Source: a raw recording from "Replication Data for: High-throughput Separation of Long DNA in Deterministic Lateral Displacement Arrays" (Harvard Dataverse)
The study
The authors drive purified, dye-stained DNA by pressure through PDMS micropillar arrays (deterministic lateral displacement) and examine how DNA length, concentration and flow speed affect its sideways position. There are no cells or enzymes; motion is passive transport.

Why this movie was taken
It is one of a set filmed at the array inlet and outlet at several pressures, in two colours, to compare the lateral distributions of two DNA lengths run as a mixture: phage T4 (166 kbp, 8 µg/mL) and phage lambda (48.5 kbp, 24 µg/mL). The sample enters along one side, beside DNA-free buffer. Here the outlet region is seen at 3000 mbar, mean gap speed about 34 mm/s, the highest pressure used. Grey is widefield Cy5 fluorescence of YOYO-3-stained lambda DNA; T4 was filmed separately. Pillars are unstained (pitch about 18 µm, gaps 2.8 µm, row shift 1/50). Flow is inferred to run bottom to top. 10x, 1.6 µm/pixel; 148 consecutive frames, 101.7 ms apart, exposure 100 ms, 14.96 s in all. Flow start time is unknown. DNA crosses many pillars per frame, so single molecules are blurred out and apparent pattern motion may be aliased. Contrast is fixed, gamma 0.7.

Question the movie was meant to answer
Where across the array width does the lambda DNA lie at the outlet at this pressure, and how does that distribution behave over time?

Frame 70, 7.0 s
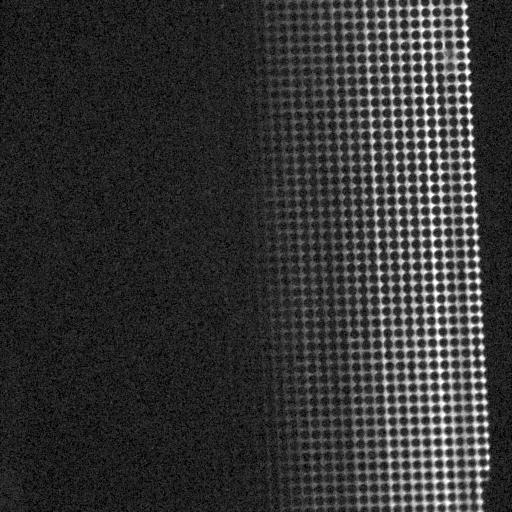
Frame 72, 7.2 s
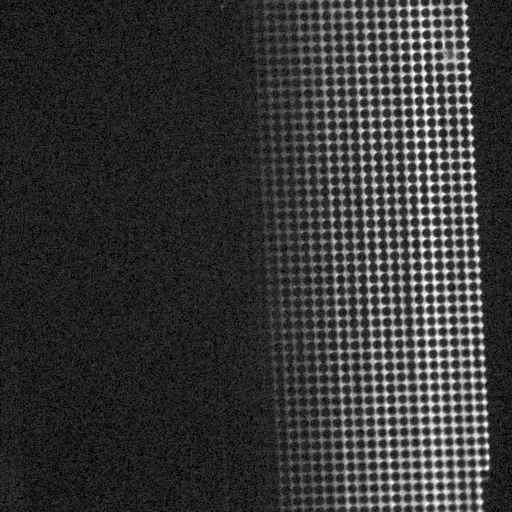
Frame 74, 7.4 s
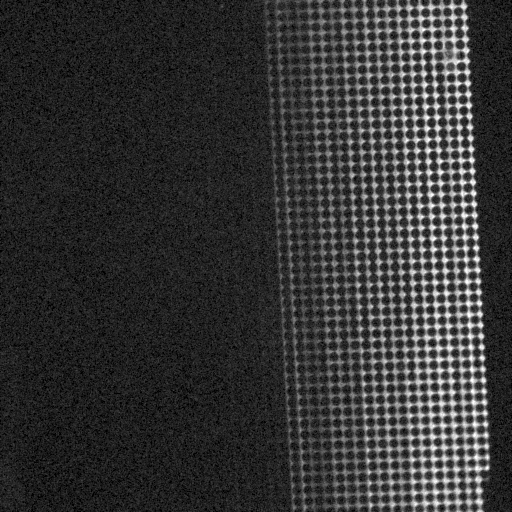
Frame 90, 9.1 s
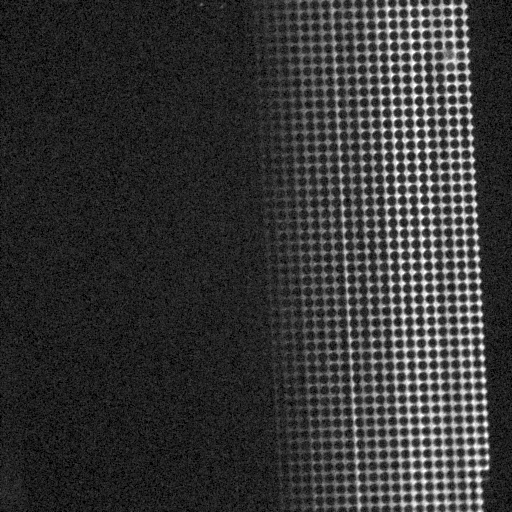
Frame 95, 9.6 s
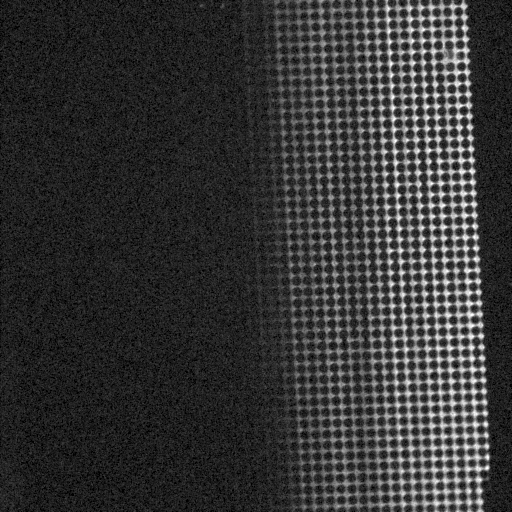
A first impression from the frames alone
Lanes inside the lambda band also keep to one pillar column, so their DNA may be bumped rather than zigzagging. Seen: intense lanes within the band follow the same pillar column through most or all of the field, just as the far lanes do. Established: with a 1/50 row shift, mean flow crosses about one column over this field, so a one-column stream of fluid-following DNA should fade from its column and rise in the neighbour. Inference: DNA in these lanes is probably displaced at every row, although the smooth background band may not be. Two transport modes could then coexist in one lambda sample, with locally concentrated or entangled DNA behaving as a larger particle. The notes used this argument for far lanes but not for lanes in the band.

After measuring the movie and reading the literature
Mid-channel DNA streaks keep to one pillar column
In this DNA-sorting pillar array, 82 of 87 bright DNA streaks away from the side wall stayed in their own pillar column across the view, while fainter DNA and DNA near the wall partly slipped to the next column, although the direction of the liquid itself could not be checked.

In a displacement array, small objects follow the fluid and fall back one column every 50 rows, while larger ones are pushed aside at each row and keep their column. The first reader saw bright lanes inside the lambda band keep one column, and inferred that their DNA is displaced, perhaps as clumps, while the smooth band may not be.

What could not be tested comes first. No movie marks the fluid, and there was no dilute or low-pressure lambda, so displacement is inferred from the designed crossing rate. Only about 39 rows at the outlet were measured.

The observation holds. Away from the side wall 82 of 87 strong lanes were in the same column at the top of the field, one was in the right column only, and chance was 19. The named lanes do the same, with slight leakage in one. Regression gives about 0.05 moved right in mid-channel, 0.24 and 0.37 nearer the wall and 0.65 in the wall column. Fluid should give about 0.5 at the wall and 0.63-0.88 elsewhere. Known synthetic transfers are recovered.

The interpretation is partly supported. Fainter DNA crosses more than bright lanes at the same place in two of four bands: 0.26 against -0.01 in k16-22, and 0.33 against 0.20 in k22-28. The k16-22 value grows with distance, is one-sided, and is not reproduced by noise. But even faint DNA crosses far less than the fluid should, so the smooth band is not simply zigzagging. This difference does not clearly repeat in any of the three other movies. An earlier test with dark gaps saw no difference. Entanglement is untested: a bright lane may just hold more DNA.

Column-keeping repeats in three of three testable movies, lambda and T4. More crossing near the wall repeats in both T4 movies but not in lambda at 1000 mbar.

The best account is that most lambda away from the wall is displaced, bright lanes most fully, with an undisplaced minority that grows toward the entry wall. The main rival is that concentrated DNA bends the local flow; related work reports local flow inside DNA waves differing from bulk flow. A linear model predicts the opposite trend across the channel, but it omits elasticity. A co-flowing small dye would decide.

The paper reports displacement at this speed and proposes a transient super-molecule, but no row-by-row transfer was found in its text. This is a new measurement of a known kind of behaviour.

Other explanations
1. Local flow is not at 1/50: viscoelastic DNA solution or stepped walls make flow more column-parallel in mid-channel (about 30 %). For: T4 and lambda have similar maps at 3000 mbar; related work reports local flow inside DNA waves differing from bulk. Against: a linear Darcy model predicts most crossing in mid-channel, opposite to the data, and flow alone does not explain faint and bright DNA differing at one position. The model has no elasticity, and about 10 rows around the wall step were not sampled.
2. Strong form of the reader's idea: lanes are entangled and displaced, smooth band zigzags (about 10 %). For: the faint-bright difference in k16-22 and k22-28; the paper's super-molecule proposal. Against: faint DNA still crosses only 0.26-0.33, far below about 0.75; no clear repeat in the other three movies.
3. Lamp flicker, stuck DNA, fixed column gain or noise (under 5 %). Against: temporal residuals used; shuffled frames give 19 of 87; noise control clean.
4. Lanes that happen not to hop (under 3 %): about 22 % of zigzag lanes would avoid a hop in 39 rows (inference), against 82 of 87 kept.

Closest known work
Nearest: PMC9611613 (opened, source). Same device and data, displacement at 34 mm/s, super-molecule idea. Left as new: the per-lane count, the fraction crossing by position, and the faint-bright comparison.
PMC10603618 (opened, passages): DNA waves whose local flow differs from bulk flow and affects DLD; no lane test seen in the passages.
PMC10893274 (opened, passages): vertical stripes most likely from sample concentration fluctuations plus viscoelastic focusing in inlet channels; its quadratic array has no row shift, and no bump or zigzag test was seen.
PMC5827740 (opened, passages): hard particles in viscoelastic DLD switch from zigzag to displacement as flow rises; intermediate mixed motion is mentioned; beads, N of 5 and 8.

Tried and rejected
My first reading, that brightness does not matter, rested on dark gaps; a direct test leaving out bright lanes went against it in the main movie, so it is withdrawn. High-pass cross-correlation: side lobes confuse the shift. Same-frame regression: understates crossing because DNA lags; replaced in checks. Time-mean band edge: confounded with illumination. Filling of the new wall column: ambiguous. Lattice angles give a row shift of about 1/41, not 1/50, which would raise expected transfer to 0.7-0.99. Crossing is similar in the lower and upper halves of the field except k16-22, 0.07 then 0.00. Exposure (100 ms) and strip averaging can blur a hop across two columns but should not create locking; they do prevent telling all molecules crossing a little from a few crossing fully.

